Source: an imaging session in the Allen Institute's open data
# A column of visual cortex that rings when the mouse is still

In this mouse, the average neuron of primary visual cortex was more active a third of a second after a picture had vanished than while the picture was on the screen. That held only when she sat still. Most flashes were then followed by a burst, a pause and a second burst, widely shared among the cells. A slow walk nearly abolished the second burst.

Under this common beat, the depths of the cortex behaved very differently. One thin sheet of cells reported the arrival and departure of a picture within about 40 ms. Cells some 40 µm lower were the least dependable about the picture and followed the beat most strongly. The deepest cells gave the most dependable account of which picture was showing. Walking quietened the top of the column and roused the bottom.

## The circuit and the experiment

Primary visual cortex receives the eye's signals through the thalamus. They arrive mainly in layer 4, spread up to layers 2 and 3, and leave for distant targets through layer 5. Inhibitory neurons and the animal's state of arousal shape every step.

The mouse, a female of about seven months, made a fast calcium indicator (jGCaMP8s) concentrated in the cell bodies of excitatory and inhibitory neurons alike. The two classes cannot be told apart here. Eight planes, each 400 µm wide, were imaged about 11 times a second at nominal depths from 52 to 306 µm. They held 3,236 neurons. Activity is given as the percentage rise in fluorescence over baseline (ΔF/F), and differences in it as points. Because the flashes fell at varying moments between imaging frames, average responses can be timed more finely than the frame rate.

She was at an early stage of training with natural pictures. One of eight pictures flashed for 250 ms, every 750 ms, with grey between, and she earned water by licking when the picture changed. Five minutes of grey screen came before and after the hour-long task, and ten showings of a 30-second film ended the session. For the first 38 minutes she caught 74% of changes, while licking to 16% of comparable repeats. After that she caught only 13%. She mostly sat or fidgeted on her wheel, and "walking" below means a typical speed of just 2.4 cm/s.

All measurements come from this one session, with one plane at each depth. Work by others is named as such, and the mechanisms are interpretations.

## Most of the column pauses and rebounds after a flash

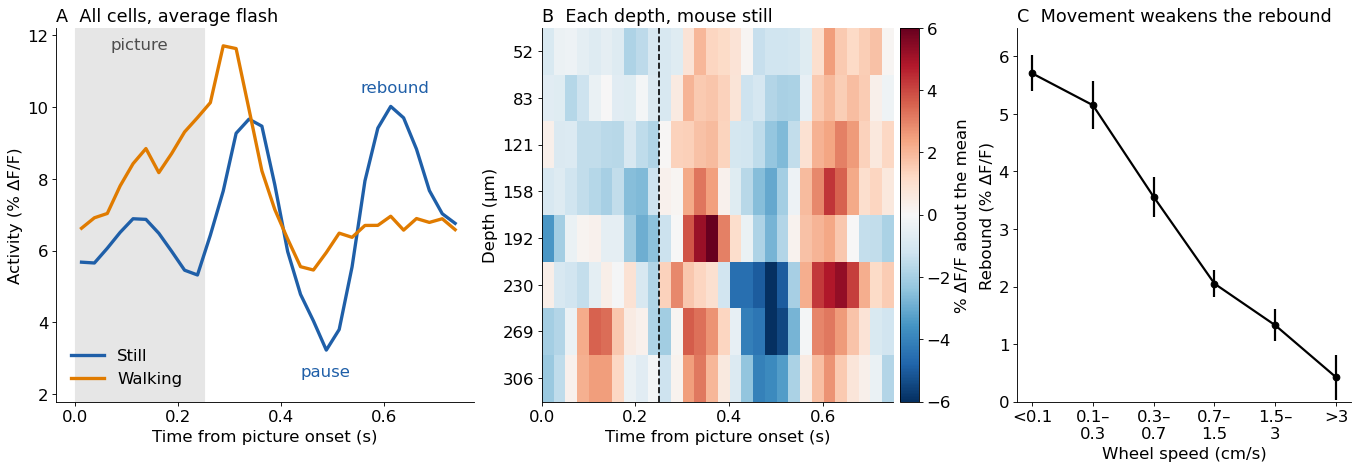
When the mouse was still, a repeated picture raised mean activity only slightly, to 6.9% at 0.12 s. A larger peak of 9.6% followed the picture's disappearance, at 0.34 s. Activity then fell to 3.3% at 0.49 s and climbed back to 9.9% at 0.62 s (panel A). The first two peaks closely follow events on the screen. The third came when the screen had been blank for 370 ms, yet it kept time with the picture's end: flashes varied slightly in length, and an extra 33 ms delayed the rebound by 30 ms. The spacing of the last two peaks corresponds to between three and four cycles a second, though a single cycle cannot establish a natural frequency.

Two thirds of all neurons (66%) rebounded reliably, compared with a handful of cells when flash times were scrambled. The share grew from 42% at 83 µm to about 85% in the three deepest planes, and the timing was nearly the same throughout (panel B, where the dashed line marks the end of the picture). All eight pictures produced a rebound. It is not merely glow from the surrounding fibres: 55% of cells kept it after that background was subtracted in full. Light from the screen cannot explain it either, because the screen was equally grey during pause and rebound.

Very little movement was needed to weaken it (panel C). The rise from pause to rebound measured 5.7 points in stillness, 3.6 at wheel speeds around half a centimetre a second, and 0.9 during walking. It was not a sign of having given up the task. In still moments it measured 6.2 points while she was working and 5.2 after she had largely stopped. Its size just before a change said little about whether she would catch that change.

Stillness alone was seldom enough. In front of a steady grey screen, shared fluctuations at 3–5 Hz had only about a tenth of the power they had during the flashes. Sharp shared pauses still occurred in the deep planes, but about three times a minute instead of about sixty. The film also brought out the fluctuations: in her rests, about a minute in all, they were several times stronger than when she ran. The column behaves like a bell that is struck mainly by vision and damped by movement.

Others have recorded visually evoked 3–5 Hz swings of membrane voltage in mouse visual cortex (Einstein and colleagues, 2017) and tied this rhythm to the loop between cortex and thalamus (Nestvogel and McCormick, 2022). A plausible reading is that the end of a picture triggers a wave of inhibition in that loop, from which the cells recover together. A similar rhythm grows with familiarity, and has been reported to weaken but persist during movement (discussed by Gao, Lim and Chubykin, 2021). Familiarity may matter here too, but the session offered no comparison of new and familiar pictures. During the task, the next flash always came too soon to show how long the ringing would have lasted.

## One thin sheet reports arrival and departure first

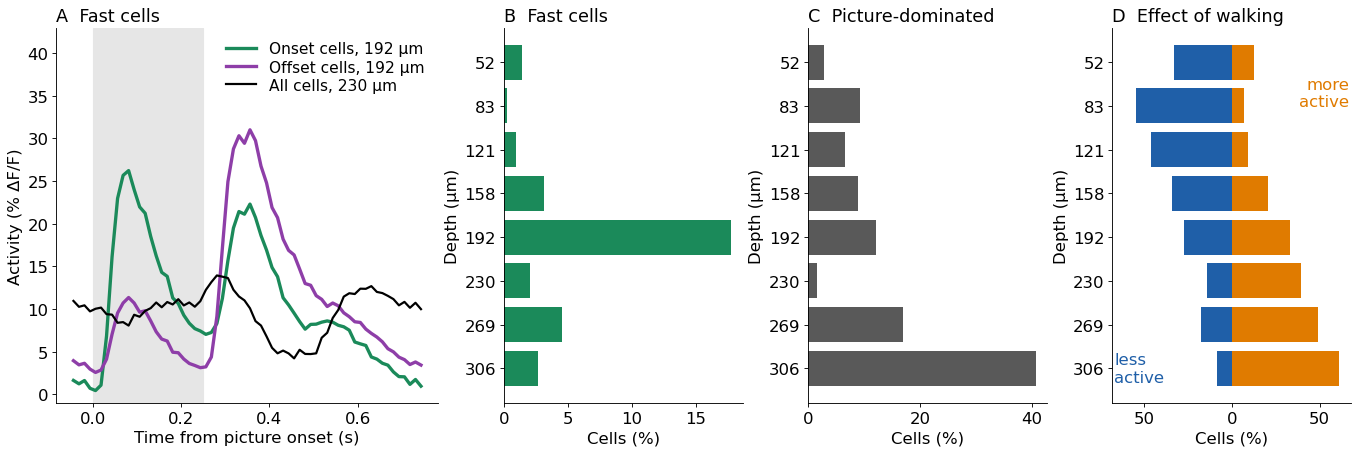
Some cells jumped by more than 10 points within 90 ms of a picture appearing or disappearing, on average over all eight pictures. There were 157 of these fast cells, and 98 lay in the single plane at 192 µm. They made up 18% of that plane, against 3% of the plane above and 2% of the plane below (panel B). The plane above was imaged at the very same instants, so scan timing cannot explain the contrast. It also held in raw fluorescence and after allowing for differences in noise.

Onset cells reached half their peak about 40 ms after the picture appeared, and offset cells about 44 ms after it vanished (panel A). The groups overlapped, and onset cells as a group also answered the disappearance. The lead extended to picture-specific responses. The average response of cells to their best picture reached half-height at 54 ms in this plane, and at 68 to 81 ms in the six other well-populated planes. The fast cells showed little of the common beat: 13% rebounded, against 60% of their neighbours, though their fading offset response could hide a small rebound.

Early, brief responses to both edges of a stimulus are what direct thalamic input should produce. The surprise is the depth, since 192 µm would ordinarily be assigned to layer 2/3. Cell bodies were small and crowded from 121 to 230 µm, about 10.7 µm across, then became sparser and larger, 12.5 to 13 µm, in the two deepest planes. My guess is that the nominal depths understate how far through the layers this column reaches, with the fast sheet in or bordering layer 4 and the large cells in upper layer 5. No anatomy was available to check this.

## The deepest cells say most dependably which picture is showing

Most neurons (85%) had some preference among the pictures, and the population identified the picture on more than 99% of held-out flashes. Only 388 cells (12%) were dominated by it, meaning that picture identity explained over half the variation in their activity from one run of repeats to the next. These were narrowly tuned: 72% responded at more than half their maximum to just one picture.

They were very unevenly placed (panel C above). They made up 7 to 12% of cells between 83 and 192 µm, only 2% at 230 µm, and 41% at 306 µm. The contrast remained among cells with equally noisy signals. The film gave independent support, with 75% of cells at 306 µm repeating their response pattern reliably, against 32% at 230 µm and 18% at 83 µm. Dependable did not mean strong. The few picture-dominated cells near the surface gave responses about twice as large as the deep ones.

The plane at 230 µm was the opposite extreme. It had the fewest picture-dominated cells, yet the highest mean activity, the largest rebound (9.8 points) and the largest response to a change of picture. Its cells were far from blind to the pictures: 82% had a preference, and together they named the picture on 95% of flashes. But their responses to the same picture fluctuated about twice as much as those at 306 µm. Fifty of them named the picture on about half of the flashes, whereas fifty cells at 306 µm managed 94%. They may be more strongly driven by the state of the network, which would blur what each says about the scene.

## Walking quietens the top of the column and rouses the bottom

Over the whole column, walking raised mean activity by about 2 points, but single cells split evenly. It raised activity in 30% of cells and lowered it in 29%, comparing the same pictures at similar times in the session. Depth sorted these cells out (panel D above). At 83 µm, 55% were suppressed and 7% enhanced. At 306 µm, 9% were suppressed and 61% enhanced. The balance shifted steadily between the two, crossing over between 158 and 192 µm.

The gradient appeared both while she worked and after she had stopped. Cells also tended to keep their relation to movement in front of the grey screen before the task (a correlation of 0.58 across cells). The crossover, however, lay deeper without pictures. In both grey periods, her small movements lowered mean activity by 1 to 3 points at every depth from 83 to 230 µm, and raised it by 1 to 2 points in the two deepest planes. A shift of the brain under the microscope is an unlikely cause, because the gradient was equally clear in the brief calcium transients that mark firing.

Suppression near the surface did not mean poorer vision. Among picture-dominated cells in the top three planes, walking raised the response to the preferred picture from 81% to 107%, while lowering activity during a typical other picture from 8.5% to 5.1%. In the two deepest planes both rose, from 40% to 59% and from 2.6% to 5.4%. Among these well-tuned cells, movement therefore sharpened the upper ones and amplified the lower ones.

Yogesh and Keller (2024) found that acetylcholine input to this area signals locomotion and boosts responses in layer 5 but not in layer 2/3. That could supply the deep half of the gradient, if those planes do reach layer 5. The upper half suggests added inhibition that only well-driven cells overcome. Arousal and movement cannot be separated here.

## The cortex keeps signalling changes that the mouse ignores

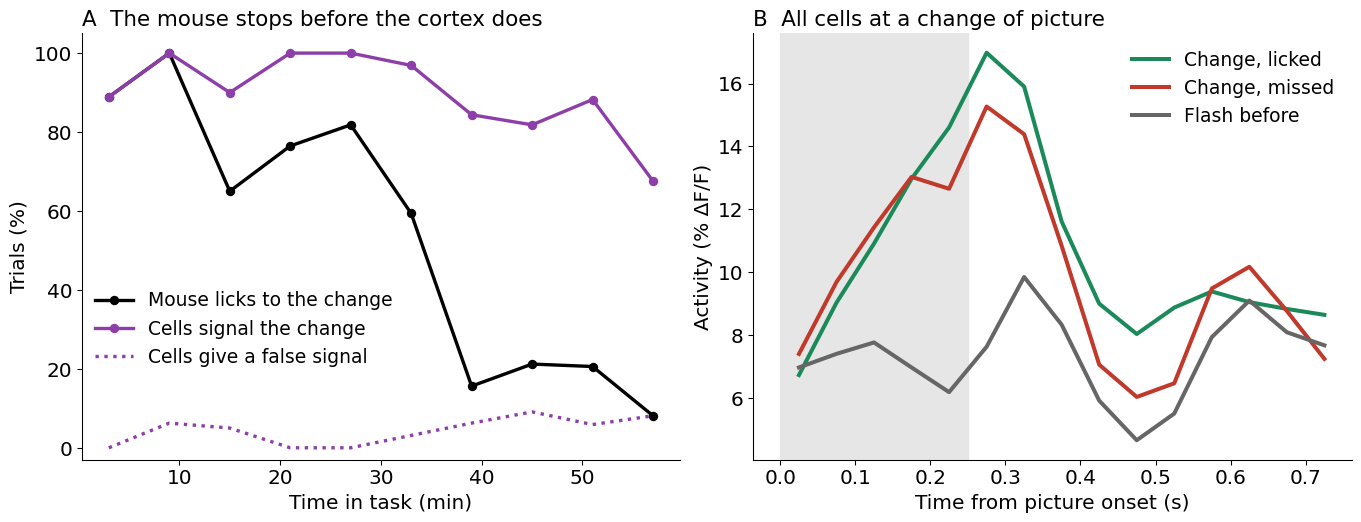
A change of picture raised mean activity to 13.0%, from 7.7% on the flash before. Of all cells, 41% responded more to the change and about 1% less. Most of the excess was gone by the next flash. Picture-dominated cells adapted only modestly, from 83% on the first showing to 72% on the second and 59% on the eleventh. This pattern is standard for the task, and probably reflects fresh inputs that have not yet adapted.

When the mouse's hit rate collapsed from 74% to 13%, the cortical signal weakened far less (panel A). The pattern of activity on a single flash revealed 96% of changes in the earlier period and 80% in the later one, with false signals on 2% and 8% of the preceding repeats. The extra response survived even on misses when she neither moved nor licked, with activity rising from 6.9% to 10.7%. Her failures therefore probably arose mostly beyond this area, perhaps because she was no longer thirsty.

Mean activity on hits and misses was indistinguishable for the first 140 ms (panel B). Between 0.2 and 0.4 s, ahead of the typical lick at 0.51 s, hits gained 1.5 ± 0.8 points after allowing for picture, time and earlier movement. That is within reach of chance, and need not be a perceptual signal. On hits she was usually already shifting on the wheel, and mistaken licks to an unchanged picture came with a rise of about 3 points in the same interval, so starting to move could account for it.

## A few cells belong to the grey screen

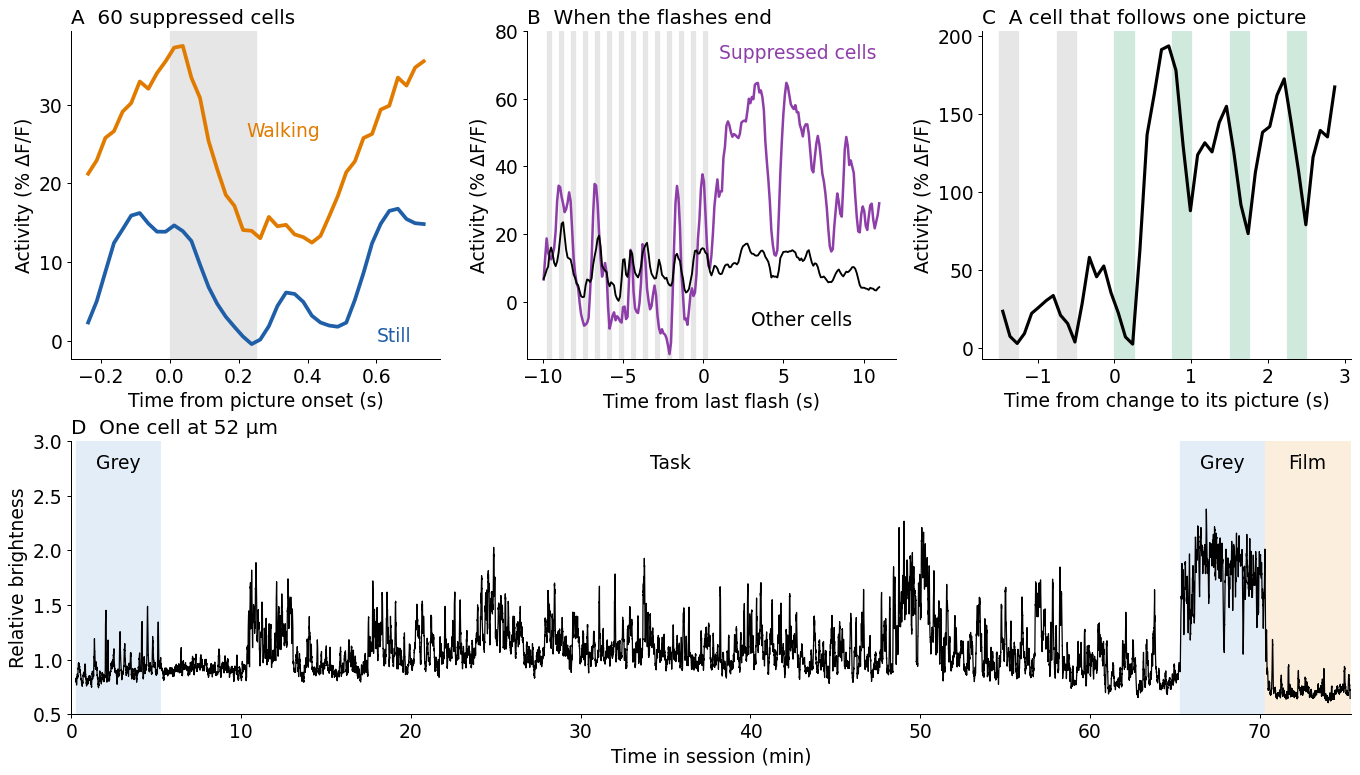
Sixty cells, about 2%, were suppressed by every one of the eight pictures. No cell passed the same test with scrambled flash times. During a flash their activity fell from about 15% to near zero in stillness, and from 37% to 13% during walking, then climbed again through the gap (panel A). They occurred at every depth, and about two thirds were excited by walking.

Their climb could be mistaken for anticipation of the next picture. But when the flashes ended, with the mouse still, they went from 10% to 46% over the next few seconds and stayed high for many more, while other cells rose only from 9% to 12% (panel B). This happened just once, but it favours release from inhibition over a timed prediction. Inhibitory neurons that make the peptide VIP behave much like this with familiar pictures (Garrett and colleagues, 2020). Some of the sixty may be VIP cells, though their spread in depth suggests a mixture.

About thirty cells, scattered from 83 to 306 µm, were most active in the gap after one particular picture. The five strongest all lay at 83 or 121 µm. One of them stayed silent during the first showing of its picture, then surged when it vanished, and dipped each time it returned (panel C, green bands). It averaged 190% in those gaps, against 65% or less after any other picture. The dips show that this is more than lingering calcium. Such a cell carries the identity of a picture that is no longer there, perhaps as a neural afterimage.

The oddest cell lay at 52 µm (panel D). It switched on within seconds of the last flash and held about 1.8 times its usual brightness for the full five minutes of grey, then shut off as the film began and the mouse started to run. Its neighbours stayed near 0.9. The same grey screen before the task had left it quiet, and it reached 1.6 for two minutes during the task, so a blank view is neither sufficient nor necessary. Nor did it simply report stillness, since it stayed bright when she fidgeted. It may be a superficial inhibitory neuron that follows some slow internal state, but that is a guess from one cell.

## Activity without pictures carries only a faint trace of them

In front of the grey screen the column stayed nearly as active as in the task. Its largest shared fluctuation moved about 90% of cells in the same direction. Pairs that fluctuated together there tended to do so from flash to flash as well, though the resemblance was modest (a correlation of about 0.3 across pairs).

Picture-dominated cells that preferred the same picture were slightly more coupled than cells that preferred different ones. On a timescale of about 0.3 s, their correlations were 0.042 against 0.033 before the task, and 0.045 against 0.035 after it. The difference exceeded every shuffle of their preferences, and involved only cells more than 30 µm apart. An hour of viewing and over a hundred rewards did not measurably enlarge it. Nor was there clear replay: the groups of cells for each picture reached even half their evoked strength for only a few seconds in total in either grey period, and no more after the task than before. The faint trace probably reflects standing connections or shared inputs among like-tuned cells, already in place when the session began.

Taken together, the session suggests that two kinds of activity share this column. A sparse, stable pattern names the picture, whether or not the mouse acts on it. Broad patterns, involving most cells, follow what her body is doing: stillness brings a pause and rebound common to all depths, and walking tilts activity from the top of the column to the bottom. In a still mouse watching a repeated picture, the common beat makes up much of the average response.

